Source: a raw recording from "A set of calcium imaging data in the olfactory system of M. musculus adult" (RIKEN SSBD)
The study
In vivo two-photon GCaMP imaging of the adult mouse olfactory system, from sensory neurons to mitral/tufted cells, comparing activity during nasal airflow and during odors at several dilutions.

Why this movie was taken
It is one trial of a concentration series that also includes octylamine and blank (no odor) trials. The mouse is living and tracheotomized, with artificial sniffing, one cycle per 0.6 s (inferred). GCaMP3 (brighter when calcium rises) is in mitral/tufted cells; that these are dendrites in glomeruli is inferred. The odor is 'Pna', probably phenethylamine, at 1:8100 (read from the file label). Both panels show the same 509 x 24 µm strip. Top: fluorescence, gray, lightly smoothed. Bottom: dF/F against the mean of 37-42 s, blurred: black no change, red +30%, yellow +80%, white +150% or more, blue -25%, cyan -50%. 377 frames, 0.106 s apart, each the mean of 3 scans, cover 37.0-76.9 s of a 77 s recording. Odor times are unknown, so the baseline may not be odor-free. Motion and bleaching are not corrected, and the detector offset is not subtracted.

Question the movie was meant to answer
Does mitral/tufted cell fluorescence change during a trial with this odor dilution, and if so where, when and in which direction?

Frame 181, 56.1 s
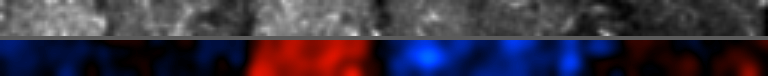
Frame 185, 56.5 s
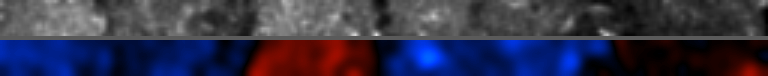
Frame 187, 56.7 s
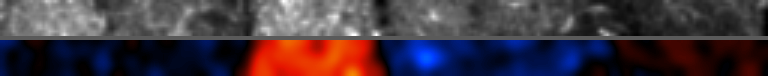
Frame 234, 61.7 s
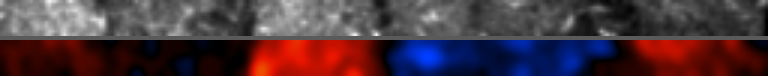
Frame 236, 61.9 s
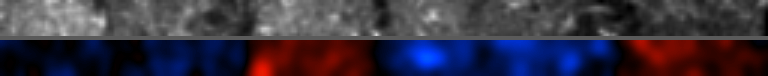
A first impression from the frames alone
A dilute amine drives one glomerulus about as strongly as a ninefold higher concentration. Here the whole broad tuft reaches 66-67% at 1:8100, and the earlier comparison found the same timing and size at Pna 1:900. Equal responses across ninefold dilution suggest a saturated high-affinity input or strong gain control. Known background: some trace amine-associated receptors, notably TAAR4, are extremely sensitive to phenethylamine, and their glomeruli cluster in the dorsal bulb. It is a guess that this is such a glomerulus, since odor identity and bulb position are not confirmed.

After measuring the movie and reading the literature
One glomerulus answers two odor dilutions equally
In one mouse, with one trial per dilution, one patch of olfactory-bulb output dendrites brightened almost equally, with nearly the same slow build-up, for an odor labelled 1:8100 and one labelled nine times stronger; whether receptors, brain circuit or similar real doses made them equal is untested.

What cannot be settled comes first: there is one trial at each Pna dilution, the dose at the nose is unknown, and no blank after Pna was offered. The cause of the equality is therefore untested.

The olfactory bulb receives each receptor type's input in its own glomerulus, where mitral and tufted dendrites carry the output. The first reader saw one glomerulus brighten as strongly at 1:8100 as at 1:900 and proposed saturation or gain control, perhaps in a trace-amine receptor glomerulus.

The observation holds, in 1 glomerulus and 1 pair of trials. Sniff peaks reach 68% and 66% and sniff-locked modulation is 0.141 and 0.143; window means are +0.500 and +0.491. All 12 sub-blocks of the tuft agree, with ratios of 0.88-1.04. Three of three non-Pna trials show no response beyond the pre-odor null. Drift, clipping and frame averaging would not produce this, though averaging hides differences under about 0.1 s.

The build-up takes about three seconds and superimposes with a 0.02 s lag, in a test that recovers injected shifts down to 0.2 s. If the climb simply followed wash-in of odor onto sensitive receptors, the stronger odor should have led by about 1.4 s (my model). So receptor saturation alone fits poorly; a slow bulb circuit, or similar real doses, fits better.

Some measurements go the other way. The stronger trial shows a small bump one sniff earlier (6.9 SD), is 12% larger in absolute gray units, and has a later, weak far-right decay. These hint at a real dose difference. Conversely, no other ROI scales with Pna dose and R1 suppression is larger at the weaker dilution. The Oca pair peaks equally across 27-fold in its own glomerulus, but its window mean is lower at the stronger dose, and 2 of 3 other ROIs, not all, differ between the doses.

The receptor identity is unsupported: the record confirms neither odor nor bulb position. Published TAAR4 and TAAR3 sensitivity would permit saturation if the odor were phenethylamine, no more.

Flat output curves are known. Mitral/tufted output varies less with concentration than input, and many such glomeruli level off or fall. The file name suggests that the source plots this series in Fig 6 and S6, which I could not open.

Verdict: a clean equality in one glomerulus of one mouse, with slightly unequal onset; a new case of a known kind at best. Repeats, the remaining Pna dilutions, a blank after Pna and a vapor measurement would decide it.

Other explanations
1. Delivered doses closer than labelled (carry-over, adsorption, mislabelling). About 0.35. For: same build-up; no other ROI scales with Pna dose - R1 suppression is larger at the weaker dilution (-0.092 vs -0.051; blank -0.058), left and far-right rises are not larger at the stronger one (+0.055 vs +0.025; +0.123 vs +0.109). If file numbers are acquisition order (inference), all three non-Pna trials offered came before Pna and cannot test carry-over. Against: the early bump at 1:900; 2 of 3 ROIs differ between Oca dilutions.
2. Chance match of two single trials. About 0.1. A 10-20% difference is not excluded; a proportional ninefold one is.
3. Indicator or display ceiling, bleaching, motion. Under 0.05; mild GCaMP3 compression is possible.
4. TAAR4 or TAAR3 glomerulus saturated by phenethylamine, a sub-case of the best guess. About 0.08. For: published EC50 1.4e-11 and 1.9e-10 M; my estimate for 1:8100 of saturated vapor is about 4e-9 M, if the label means that. Against or untested: 'Pna' is only guessed to be phenethylamine (pentanal or pentanoic acid also fit); bulb position unknown; slow build-up.

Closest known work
Nearest: PMC5517565 (Storace and Cohen 2017; opened at passages). Same: mitral/tufted glomerular output varies less with concentration than receptor input. Differs: input and output both measured, other odors, calcium dye and voltage signals. Left as new: only the sniff-resolved equality, with a slow build-up, in one glomerulus.
PMC11908152 (2025 preprint; opened): many mitral/tufted glomeruli level off or fall at higher concentration, explained by saturating high-affinity input plus inhibition. Differs: awake, GCaMP6f, hundreds of glomeruli, full curves.
PMC6056506 (2018; opened at passages): TAAR4 and TAAR3 glomeruli very sensitive to phenylethylamine. Differs: sensory axons, identified receptors.
PMC12236928 (2025 preprint; opened at passages): glomeruli responding at all concentrations largely keep their latency rank. Differs: rank order, not amplitude.
PMC6597857 (opened at passages): artificial inhalation, mitral/tufted timing; no concentration comparison in the passages returned.

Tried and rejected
Earlier Oca onset at the stronger dose (55.13 vs 55.34 s): rejected as a dose marker, same sniff phase (0.67 vs 0.70 cycle).
First palette under-read dF/F; replaced in a check.
Later far-right half-fall at Pna 1:900 (62.97 vs 62.33 s): would suggest a higher dose, but the signal is weak; noted, not used.
Early bump at Pna 1:900: I first dismissed it as noise; a check puts it at 6.9 SD, so it is kept as evidence against identical timing, in one trial only.
Neighbours all changing with Oca dose: narrowed to 2 of 3 ROIs.
Right-hand dimming as odor inhibition: the blank dims too, so at least part is not odor-specific.

